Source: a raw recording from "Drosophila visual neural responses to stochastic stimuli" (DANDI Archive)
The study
The authors image neurons of the motion-detection circuit in the optic lobe of living fruit flies by two-photon microscopy during visual stimulation. They alter ion channel expression in single cell types to ask how the timing of excitatory and inhibitory inputs sets the speed tuning of the direction-selective T4 (light-edge) and T5 (dark-edge) cells.

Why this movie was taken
It is one of many recordings across manipulated and control flies; nobody chose it for what it shows, and it may be uneventful. This female fly has RNAi against the calcium channel cacophony in CT1, an amacrine cell that inhibits T4. T4 and T5 express GCaMP6f (brighter when calcium rises). Left: fluorescence, fixed contrast. Right: dF/F against each pixel's 25th percentile in the clip, black -35.6% to white +342.1%. The session included isolated bars, but what was shown during this clip is not stored. The clip covers 0 to 59.69 s (195 frames, about 0.31 s apart, each averaging 4 raw frames), the opening part of 12762 raw frames; times assume 13 Hz. Scale not recorded. Frames are smoothed and appear motion-corrected, which can leave black margins and jumps; 4 raw frames were shifted back. Horizontal stripes or uniform flicker are probably stray stimulus light.

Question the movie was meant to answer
When, where and how strongly, if at all, does T4/T5 calcium change during visual stimulation in a fly with this CT1 manipulation?

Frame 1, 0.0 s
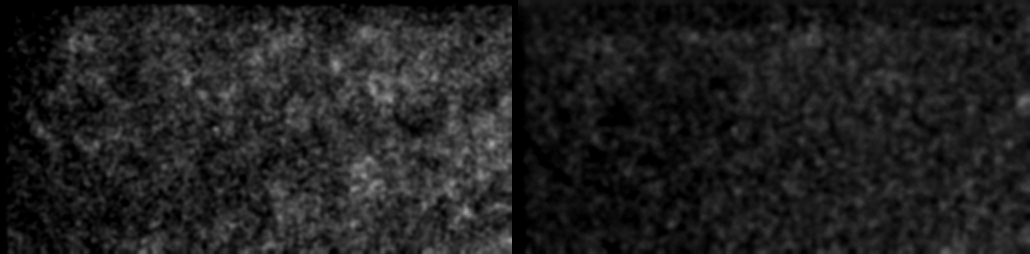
T4 and T5 neurons in the fly's optic lobe compute the direction of motion, and their calcium is read here through GCaMP6f. From other work, each T4 dendrite in the medulla combines excitation from cells such as Mi1 and Tm3 with offset, differently timed input from Mi9, Mi4, C3 and CT1, so an edge moving in the preferred direction excites it most. T5 does the equivalent for dark edges in the lobula, where CT1 also contacts its dendrite on the null side (PMC7069908). Both send axons to the lobula plate, where four subtypes, one per direction, end in separate layers. CT1 is a single giant amacrine cell per side whose terminals act almost independently, column by column. Cacophony is the main presynaptic calcium channel, so its knockdown probably weakens or retimes GABA release from CT1, which could broaden or strengthen responses of both T4 and T5 or shift their speed tuning.

At the start the population is close to rest. Resting GCaMP6f signal fills a patchy neuropil, probably packed T4/T5 processes, somewhat stronger toward one side, but no single axon or layer can be resolved. The dF/F map is dark and grainy almost throughout, including the close-up, with no compact group of terminals clearly raised. One frame cannot say whether a stimulus is present or whether inhibition is altered.

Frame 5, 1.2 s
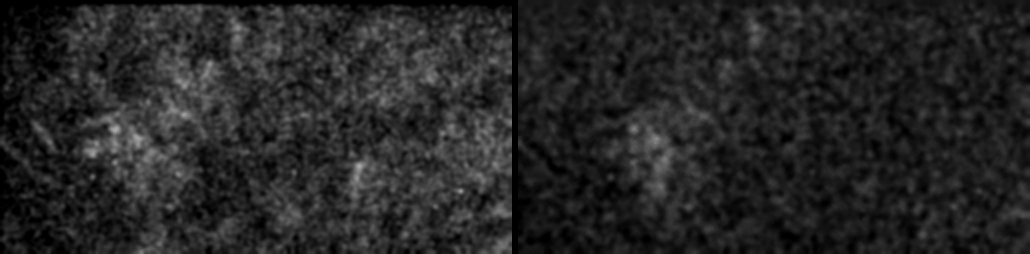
A local group of T4/T5 processes is now taking up calcium while most of the population stays near rest. In the neuropil that was dimmer at the start, dF/F is barely raised at 0.6 s, clear by 0.9 s and strongest at 1.2 s, when its core is at roughly twice baseline. A much smaller spot near the tissue margin also brightens from about 0.6 to 0.9 s.

GCaMP6f can rise within a few hundred milliseconds, so this slower ramp probably reflects continuing depolarization or recruitment of neighbouring cells. T4/T5 are retinotopic, so a compact patch fits a local stimulus such as a bar reaching those cells' receptive fields, but spontaneous activity is possible. A small focus shift could contribute, though a nearby process elsewhere keeps its place and shows no matching dF/F rise. Whether weakened CT1 inhibition enlarges this response cannot be judged without a control.

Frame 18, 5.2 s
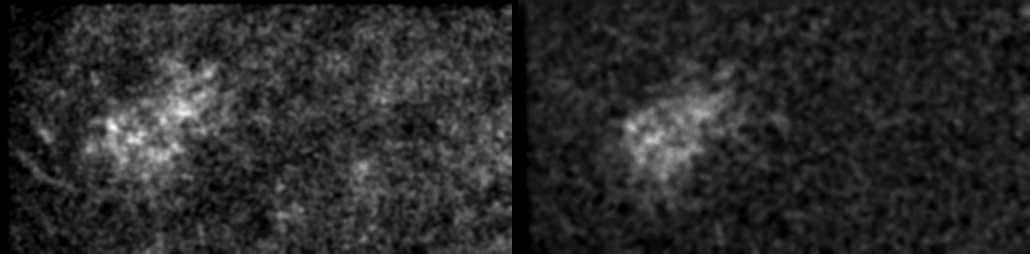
The responding T4/T5 group stays active and its calcium keeps climbing, so this is not a single brief burst. The core rises almost steadily, from about 75% dF/F at 1.5 s to 95% at 2.8 s and 137% at 5.2 s, with its brightest spots above 200%. Signal also extends obliquely along the adjoining neuropil, which goes from about 50% at 4.0 s to about 80% at 5.2 s. The original core does not fade as the extension brightens, so the activity is widening rather than travelling. The rest of the population stays near baseline.

GCaMP6f usually decays within about a second, so four seconds of elevation needs sustained or repeated drive. That weakens the idea of one bar passing once. A local stationary or flickering stimulus or spontaneous depolarization remain possible. Tissue shifts slightly near 4.6-5.2 s, but a resting process outside the patch keeps its brightness, so refocusing is unlikely to explain the whole ramp. Weakened CT1 inhibition could prolong T4/T5 depolarization, but two other flies with the same knockdown and a genetic control stay much closer to baseline over these seconds, so the elevation is not a regular effect of the manipulation.

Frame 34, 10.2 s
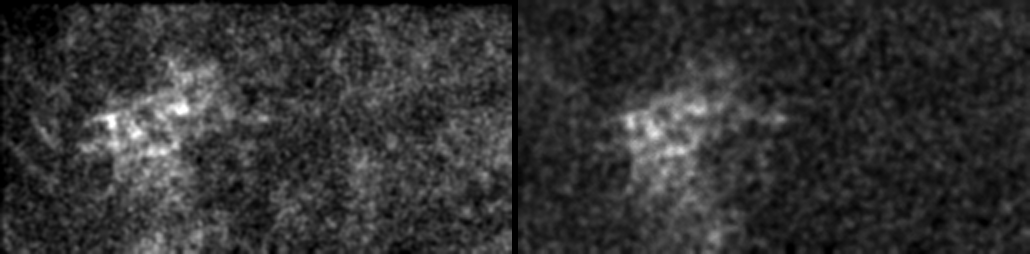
The same T4/T5 group holds its elevated calcium for another four seconds, then the signal widens near the end. From 5.2 to 9.2 s the patch stays in place at a plateau, the core averaging about 130-150% dF/F, without decaying or showing a clear on-off rhythm. Its signal concentrates into bright strands and spots around darker gaps, probably the more active terminals or branches packed around profiles that lack GCaMP6f. A thin process leading away flickers and is clear at 10.2 s. Between 9.2 and 10.2 s calcium also rises in the neuropil at the field's edge, to about 60-70%; the rest of the population stays near baseline.

A passing bar would not hold one patch active this long, so tonic local drive or spontaneous depolarization fits better. Slow drift of brighter processes into focus could add to it, but resting structures elsewhere keep their pattern and brightness, so it is unlikely to be the main cause. The new signal at the edge may be a separate visual response: other flies of the same study, including a genetic control, also begin to respond at about 9-10 s. Nothing here isolates an effect of CT1.

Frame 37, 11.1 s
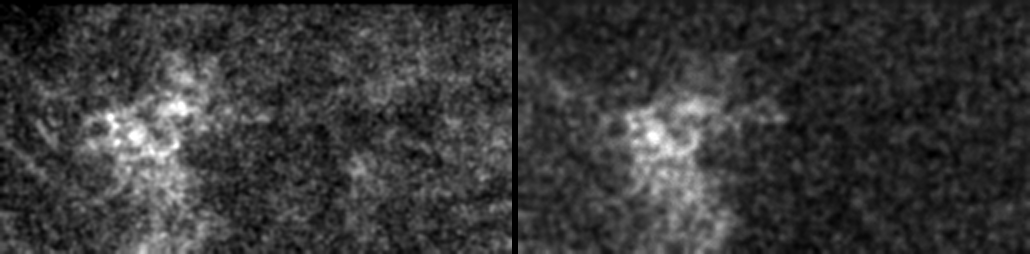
The active T4/T5 region now reaches through the neuropil to the field's edge, joining the original patch and the edge signal into one band. The intervening processes rise by 10.5 s, and the band is broad and fairly even at 10.8 s and still raised, at perhaps 100% dF/F, at 11.1 s. The old core stays brightest and the rest of the population remains near baseline, so activity is again widening rather than travelling.

Focus or tissue movement contributes: strands blur and the thin side process nearly vanishes at 10.5-10.8 s, then both return. Because a similar strand pattern is back at 11.1 s while the band remains brighter than at 10.2 s, a calcium rise in neighbouring processes is plausible, though slower focus drift is not excluded. The neighbours could share a widening visual drive or spontaneous depolarization. Weaker CT1 inhibition might permit such spread in T4, but T4 and T5 are not separable here.

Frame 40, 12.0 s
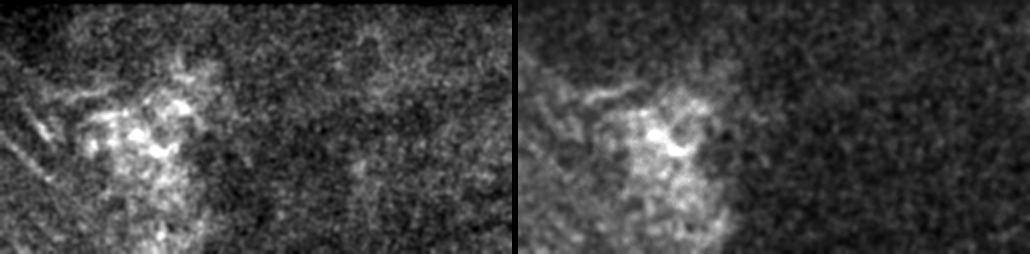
The raised GCaMP6f signal now extends across the T4/T5 band's other flank, into neuropil and fibres that were near baseline. A diffuse dF/F rise there is about 45% at 11.4 s, 70% at 11.7 s and close to 100% at 12.0 s, while the original core reaches its strongest level so far. Most of the population beyond the band's opposite edge stays near rest.

Thin, nearly straight processes, probably axons or neurites, brighten beside the patch, and another strand appears next to the core. Small tissue movements contribute, because the core's strands blur at 11.4 s and then return. However, the resting texture elsewhere does not change, so wholesale refocusing is unlikely. In a genetic control of the same study, fibres and neuropil at the corresponding flank also brighten at about 12 s, so a real calcium rise in T4/T5 axons and their neighbours, driven by a stimulus shared across recordings, is the better reading. It would need the stimulus log to confirm. A similar rise in a control also means that the flank's recruitment is not by itself an effect of CT1 knockdown.

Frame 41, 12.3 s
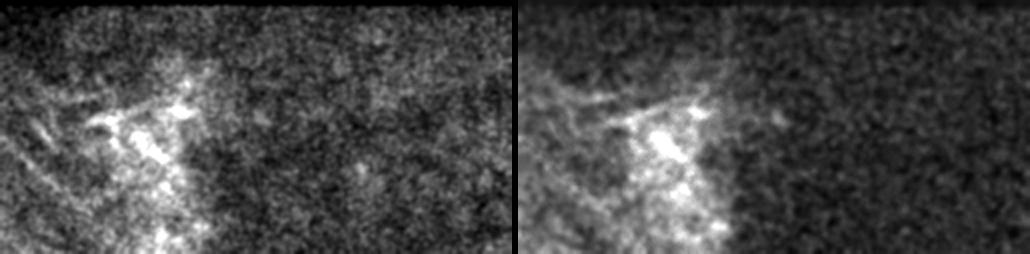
The active T4/T5 band takes a sharp step up, strongest in the lobe away from the core. Within one 0.3 s step that lobe climbs from about 150% to more than 200% dF/F, and the flank beside the fibres keeps rising to about 115%, while the core gains less in proportion and nears the top of the scale. A step this fast fits strong drive to many terminals together, as GCaMP6f can brighten within a few hundred milliseconds.

Fine structure is rearranged at the same moment. The two brightest core spots form one straight, thick profile, the curved process that wrapped a dark gap beside them has largely gone, and a thin oblique strand and several compact spots, probably terminals or varicosities, stand out along the band. A neighbour's loss of outline together with a new strand points to some tissue movement, so the change in the core's shape is not secure evidence of stronger drive there. The broad gain across lobe and flank is harder to explain that way. The opposite neuropil stays near rest apart from one faint, single-frame spot.

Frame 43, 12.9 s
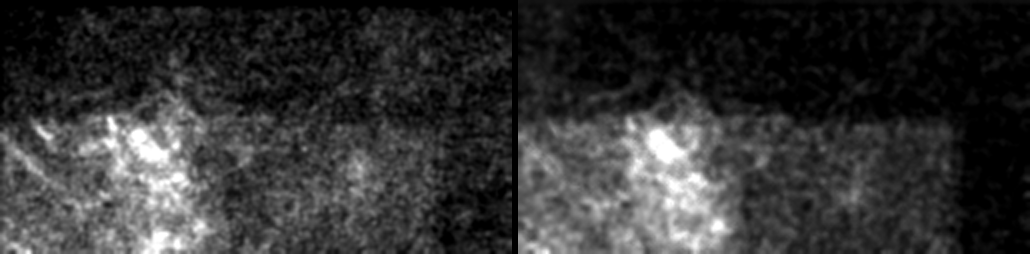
The most active T4/T5 processes keep their high calcium, and the sudden dimming of the neuropil along two margins is not the cells falling silent. The loss stops at straight, perpendicular borders that cut across the tissue, and faint curved processes still show inside the darkened zone. That fits motion correction leaving blank margins in some of the averaged raw frames, so dF/F there says nothing about inhibition or calcium clearance.

Within the band, the core stays near the top of the dF/F scale. At 12.6 s it broadens and a thin oblique process, probably a neurite, extends from it; by 12.9 s that process has largely gone and the core is a compact, thick profile. Such quick rearrangement again fits tissue movement, although the core's persistence supports a genuinely bright structure. The opposite neuropil looks slightly raised inside the borders, but mixing misaligned frames could cause this, so I would not call it new T4/T5 recruitment or a CT1 effect.

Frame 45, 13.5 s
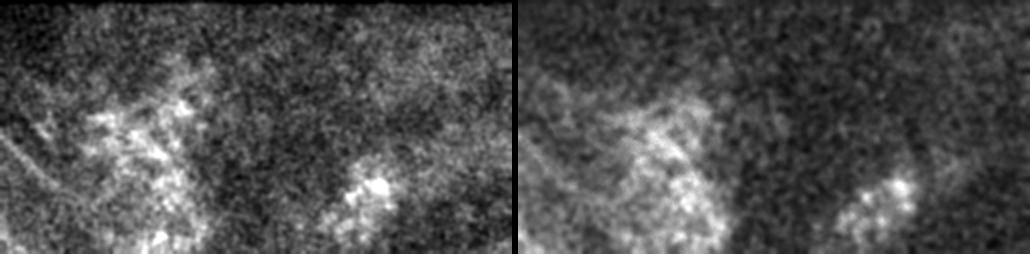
A second group of T4/T5 processes now lights up in the opposite neuropil, which had stayed near rest, while the original core loses its brightest profile. A faint oblique streak at 13.2 s becomes a compact cluster of bright spots by 13.5 s, the brightest above 300% dF/F, and the active area has already moved away from the old band. The neuropil between the two groups stays low, so this is not the old band spreading.

GCaMP6f can rise this fast, and the spots are probably terminals of retinotopically separate cells driven by a stimulus. In other flies of the same study, including a genetic control, activity also moves away from the fibre side of the neuropil at about 12-14 s, which suggests a stimulus shared across recordings. The streak turns into spots just as the core shrinks from a thick, near-saturated profile to thinner strands, so a small change of imaged slice is not excluded. The core's average falls by less than a tenth, so its loss of peak brightness is not evidence of fast calcium clearance or restored inhibition. Neuropil signal has returned across the former blank margins, supporting the motion-correction explanation. Because a control responds at this time too, the response cannot be credited to CT1 knockdown.

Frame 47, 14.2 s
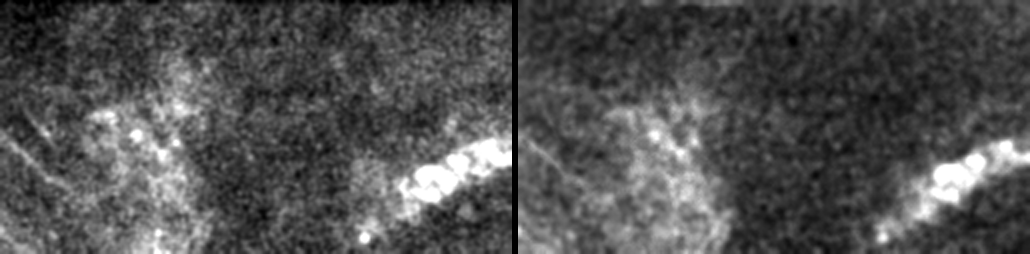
The second T4/T5 group is now strongly active, and its calcium signal moves along a narrow strip of neuropil toward the field's edge. The compact cluster becomes a beaded chain by 13.8 s. By 14.2 s the middle and outer beads have merged and saturated above 342% dF/F, while the processes that lit first have mostly faded, leaving one small spot at the trailing end. Unlike the early growth of the older band, which widened in place, this activity travels. The beads are probably neighbouring axon terminals in one layer, perhaps of the lobula plate, though the anatomy is not labelled.

Because T4/T5 are retinotopic, a bar or edge crossing the visual field would recruit neighbours in this order. The straight fibres across the field barely move, so a focus change is an unlikely cause, although local tilt is not excluded. The older band dims modestly, its core reduced to small spots, so the two groups are not rising together. A genetic control of the same study shows activity travelling in the same direction at this time, so a strong travelling response is not in itself a sign of weakened CT1 inhibition.

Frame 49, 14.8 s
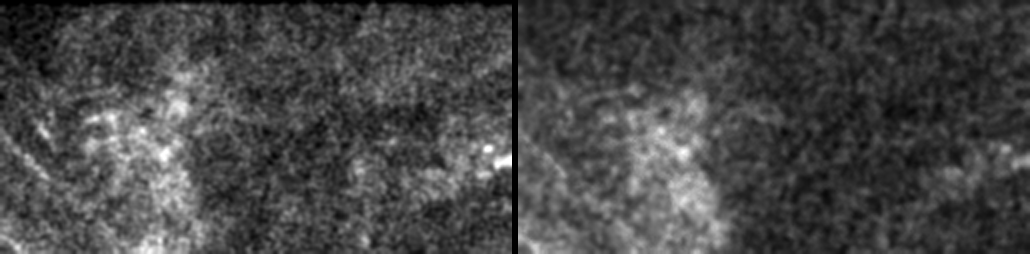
The second T4/T5 group is switching off, and its calcium falls in the order in which it rose. The small spot at the trailing end is almost gone by 14.5 s, when the merged middle beads separate again into individual profiles. By 14.8 s those have dropped from above the dF/F ceiling to perhaps 100%, and only the process at the field's edge is still clearly bright.

The beads dim largely in place, so calcium clearance after a brief drive explains this better than loss of focus. About 0.6 s is compatible with GCaMP6f decay, although clipping at 14.2 s prevents a rate estimate. A moving bar or edge leaving these cells' receptive fields would end the response in this sequence.

The older band stays raised over the same interval, so its sustained signal is not the indicator's slow decay. It probably reflects tonic drive or a shifted baseline from tissue movement. The fast shut-off shows no obvious prolongation here, but without a control that does not test CT1's role.

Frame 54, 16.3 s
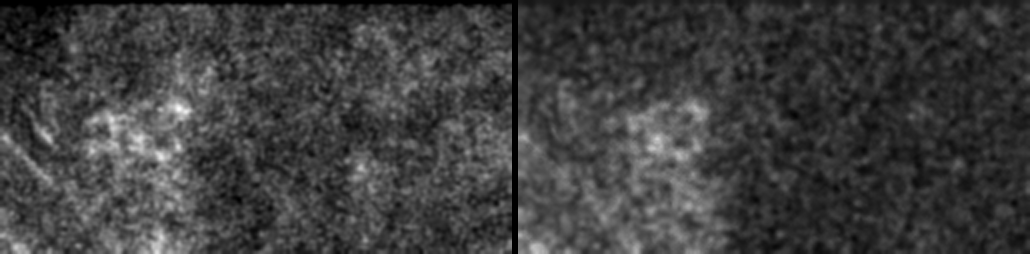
The second T4/T5 group has finished its response and stays silent: its last bright process, at the field's edge, is almost at background by 15.1 s, and nothing re-emerges there through 16.3 s. From the first streak, the whole event lasted about two seconds. That fits a transient stimulus crossing these receptive fields, with GCaMP6f unbinding calcium once the drive ended.

The older band is losing signal too, but more slowly and without pausing. Between 14.8 and 16.3 s its core falls from about 185% to 145% dF/F and the lobe farther along the band from about 165% to 110%, continuing a decline that began soon after 13 s. The lobe is left as a diffuse haze, while processes around the dark gaps of the core stay raised. The two neuropils therefore switch off at clearly different speeds, so the band's slow fall cannot be the indicator's decay alone; drive to its cells is probably waning. A thin oblique strand appears at 15.7-16.0 s and is lost by 16.3 s, so small tissue movements still reshape the detail. A decline makes a fixed, purely tonic drive less likely, but says nothing specific about CT1.

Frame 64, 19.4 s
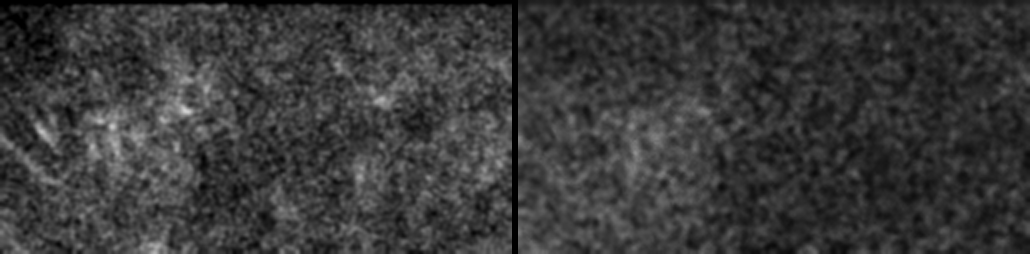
The older T4/T5 band is on its way back toward rest but has not reached it. Its dF/F falls gradually and across the whole band, with no wave of shut-off along it. By 19.4 s the core is down from about 145% to 90% and the lobe beyond it from about 110% to 55%, while the rest of the neuropil sits near 30%. The core thus remains some 60 points above its surroundings, and the lobe, which fades faster, about half that.

GCaMP6f alone would clear faster than this, since the band takes about two and a half seconds to lose half its excess signal, so depolarization is probably waning or cells are dropping out one by one. The second group, by contrast, shut off within about a second and remains silent. The roughly 30% offset across the field is probably stray light rather than weak activity in every cell, because the almost tissue-free corner glows with it.

The flanking fibres stay visible and fluorescent profiles persist around the core, so wholesale loss of focus is unlikely. A curved strand in the core, clear at 16.9 s, fades and partly returns at 18.8 s, so small tissue movements still contribute. The decline shows the elevation is reversible, but whether weakened CT1 inhibition prolonged it cannot be judged.

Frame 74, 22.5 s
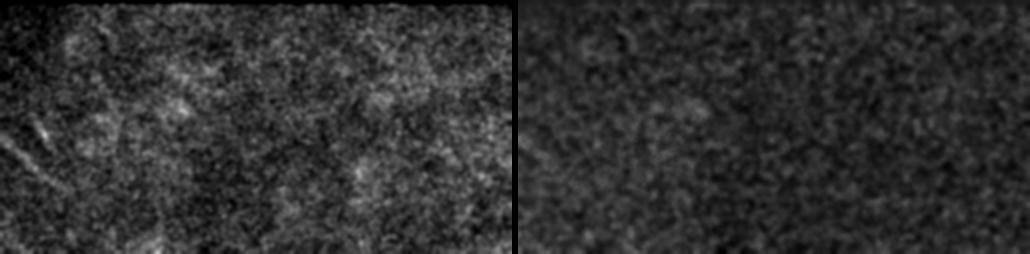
The older T4/T5 band is now close to rest, near the end of the slow decline that began at about 13 s. Its diffuse dF/F haze is still visible at 20.3 s, when the core exceeds the neighbouring neuropil by about 50 points, and thins through 21.5 s. By 22.5 s the core is only some 20 points above its surroundings and the lobe beyond it less than 10, apart from one faint spot at the band's edge. The second group stays silent, so most of the imaged population is quiet together.

No shut-off wave crosses the band, which fits fading drive to many processes better than an edge leaving their receptive fields one after another. The fibres flanking the band remain sharp while the haze disappears, which makes a real fall in calcium more likely than wholesale loss of focus. Small bright outlines in the core change shape between 20.9 and 21.8 s, probably because of slight tissue movement, and are too brief and weak to count as new responses. This return toward rest shows that the CT1 manipulation does not leave these cells permanently active, but its effect on response duration remains untested.

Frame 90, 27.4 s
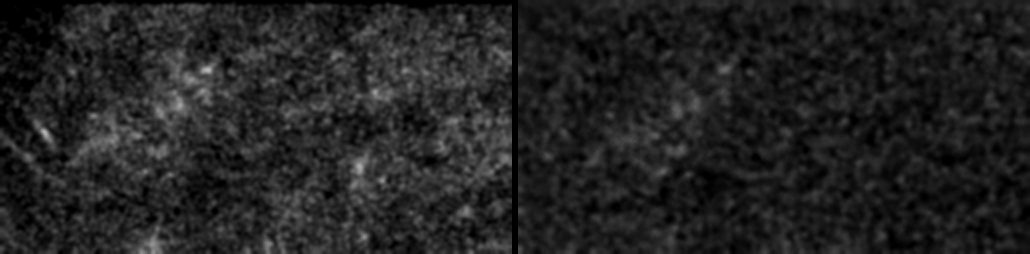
The older T4/T5 band becomes active again, but only weakly, within about a second of reaching rest at 24.0 s. The order is loose but visible: the lobe near the field's edge rises first, by about 20 points at 24.3-24.6 s, then the core, which peaks near 25.8 s at about 55 points above its surroundings with spots above 100% dF/F, and last the oblique extension, most active at about 26-27 s. By 27.4 s only scattered, weaker signal remains along the oblique band. The second group shows no clear response.

A sequence through neighbouring processes is what a stimulus moving across retinotopic receptive fields would give. Timing supports a visual drive: other flies of the same study, including a genetic control, also respond at about 24-26 s, and there more strongly. Spontaneous activity is therefore less likely, although the amplitudes here are small. Signal across the rest of the field falls slightly, together with the glow in the almost tissue-free corner, so stray light is changing; this sharpens the patch's contrast but cannot create its local rise. The flanking fibres persist, so wholesale refocusing is unlikely. A response that is weaker here than in other flies of the same knockdown cannot be ascribed to CT1.

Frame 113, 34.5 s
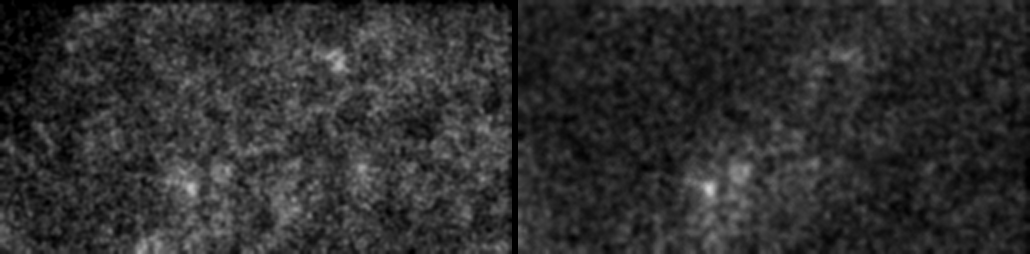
The T4/T5 population first falls quiet, then a strong wave of calcium travels across the neuropil toward the older band. The band's weak reactivation is gone by 29.8 s, and dF/F stays flat across the field through 32.6 s. A faint patch then appears on the far side at 32.9 s, and the active zone advances every 0.3 s: through the processes around a profile already visible at rest at 33.2-33.5 s, to their neighbours nearer the band at 33.8 s, where many pixels pass the 342% ceiling. By 34.2-34.5 s it is weaker and has reached the neuropil bordering the band, leaving the first processes silent. Each stretch is active for well under a second.

Because T4/T5 are retinotopic, this orderly handover is what one bar or edge crossing the visual field would produce. It runs opposite to the wave at 13-15 s, at a similar speed, and along an adjacent strip that overlaps the earlier one very little. That is what two subtypes with opposite preferred directions, ending in neighbouring lobula plate layers, would give, although the layers are not labelled. A fainter patch farther along an oblique line moves the same way, perhaps in another layer. A genetic control of the same study shows a wave in this direction at the same time, so the response is probably stimulus-driven and not produced by CT1 knockdown.

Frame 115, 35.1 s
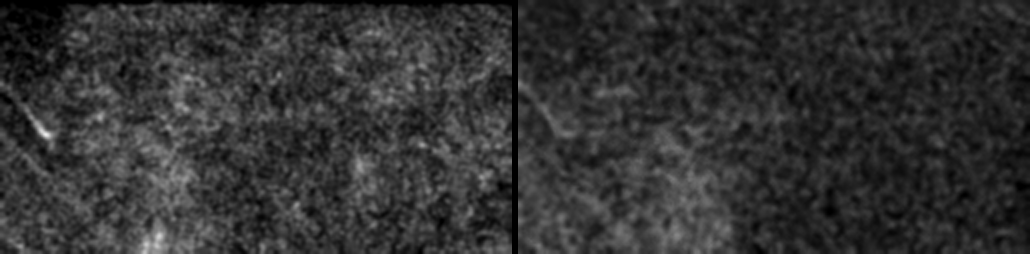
The travelling T4/T5 response now enters the older band and dies down as it passes through. At 34.8 s the bright foci that bordered the band have gone, and the band's lobe is active instead, at about 90% dF/F, as a diffuse patch with a thin strand and a separate spot at its far end. By 35.1 s the core has followed, at about 60%, and the signal is spreading on toward the flanking fibres as a broad, low haze. The faint patch farther along the oblique line is almost gone by 34.8 s.

Loss of the foci therefore mainly reflects activity moving on to the next processes, in the order expected of a stimulus still crossing the visual field. The response is weaker and broader here than in the strip it came from, perhaps because these processes are more mixed or less well driven. One flanking fibre also returns sharply at 35.1 s with raised dF/F. A small shift in the imaging plane may add to that, but fibres at this flank brighten in a genetic control at the same stage too, so calcium in axons is plausible. A similar spread in a control also means that the haze does not show that CT1's knockdown broadens responses.

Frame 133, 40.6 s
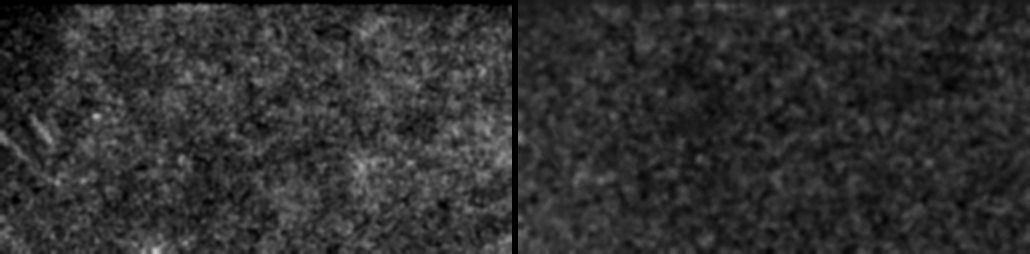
The T4/T5 population settles toward rest, and no new group responds. The haze left by the travelling response fades at different speeds across the neuropil. The band's core loses its excess within about three seconds and matches the surrounding neuropil by about 38.5 s, and the lobe is down to some 15 points above it by 39 s. The neuropil beside the flanking fibres declines more slowly and is still about 20 points above its surroundings at 40.6 s, so the haze shrinks toward that side.

This is slower than GCaMP6f usually needs to clear, so drive to many processes there may be waning gradually. A flanking fibre and a short strand near it, both raised in dF/F at 35.1-36.0 s, lose that signal by about 37 s; slight tissue movement may contribute, although the resting texture elsewhere stays the same. A field-wide offset of about 25% persists throughout and is shared by the nearly tissue-free corner, which points to stray light rather than activity in every cell.

The quiet period shows that strong activity here is intermittent. It may reflect a gap between stimuli, but it does not test CT1's role.

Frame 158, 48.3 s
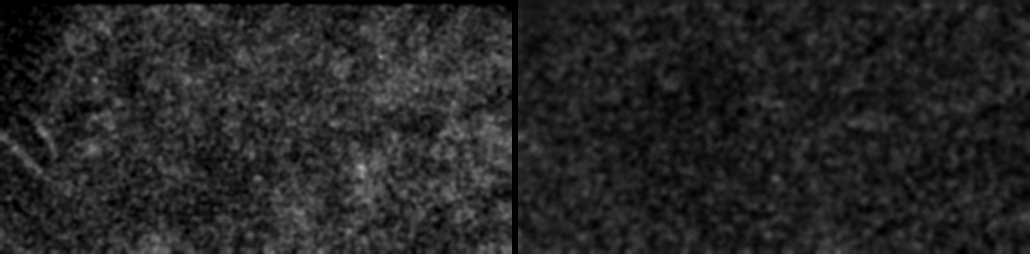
The T4/T5 population stays without a clear response for almost eight more seconds. The sites of the older band, the second group and the wave at 33 s show no rise above their surroundings. The neuropil beside the flanking fibres loses most of its residual signal, from about 20 points above the field to about 10 by 44-45 s. Between about 46 and 48 s the dF/F of the whole field drops from some 25% toward 5%, together with the glow of the nearly tissue-free corner, so this is a fall in stray light rather than calcium leaving the cells. A small profile in the neuropil brightens and dims slightly at rest, but has no distinct dF/F rise, so it is not a response.

The fibres and the main resting profile remain visible, so the silence is unlikely to come from losing the imaging plane. Other flies of the same study, including a genetic control and two with the same knockdown, respond at about 46-48 s. If the sequence was the same here, a stimulus was probably shown and failed to drive these cells, perhaps because it missed their receptive fields. Sustained quiet again shows that CT1's knockdown does not cause continuous strong activity here, but leaves its effect on driven responses untested.

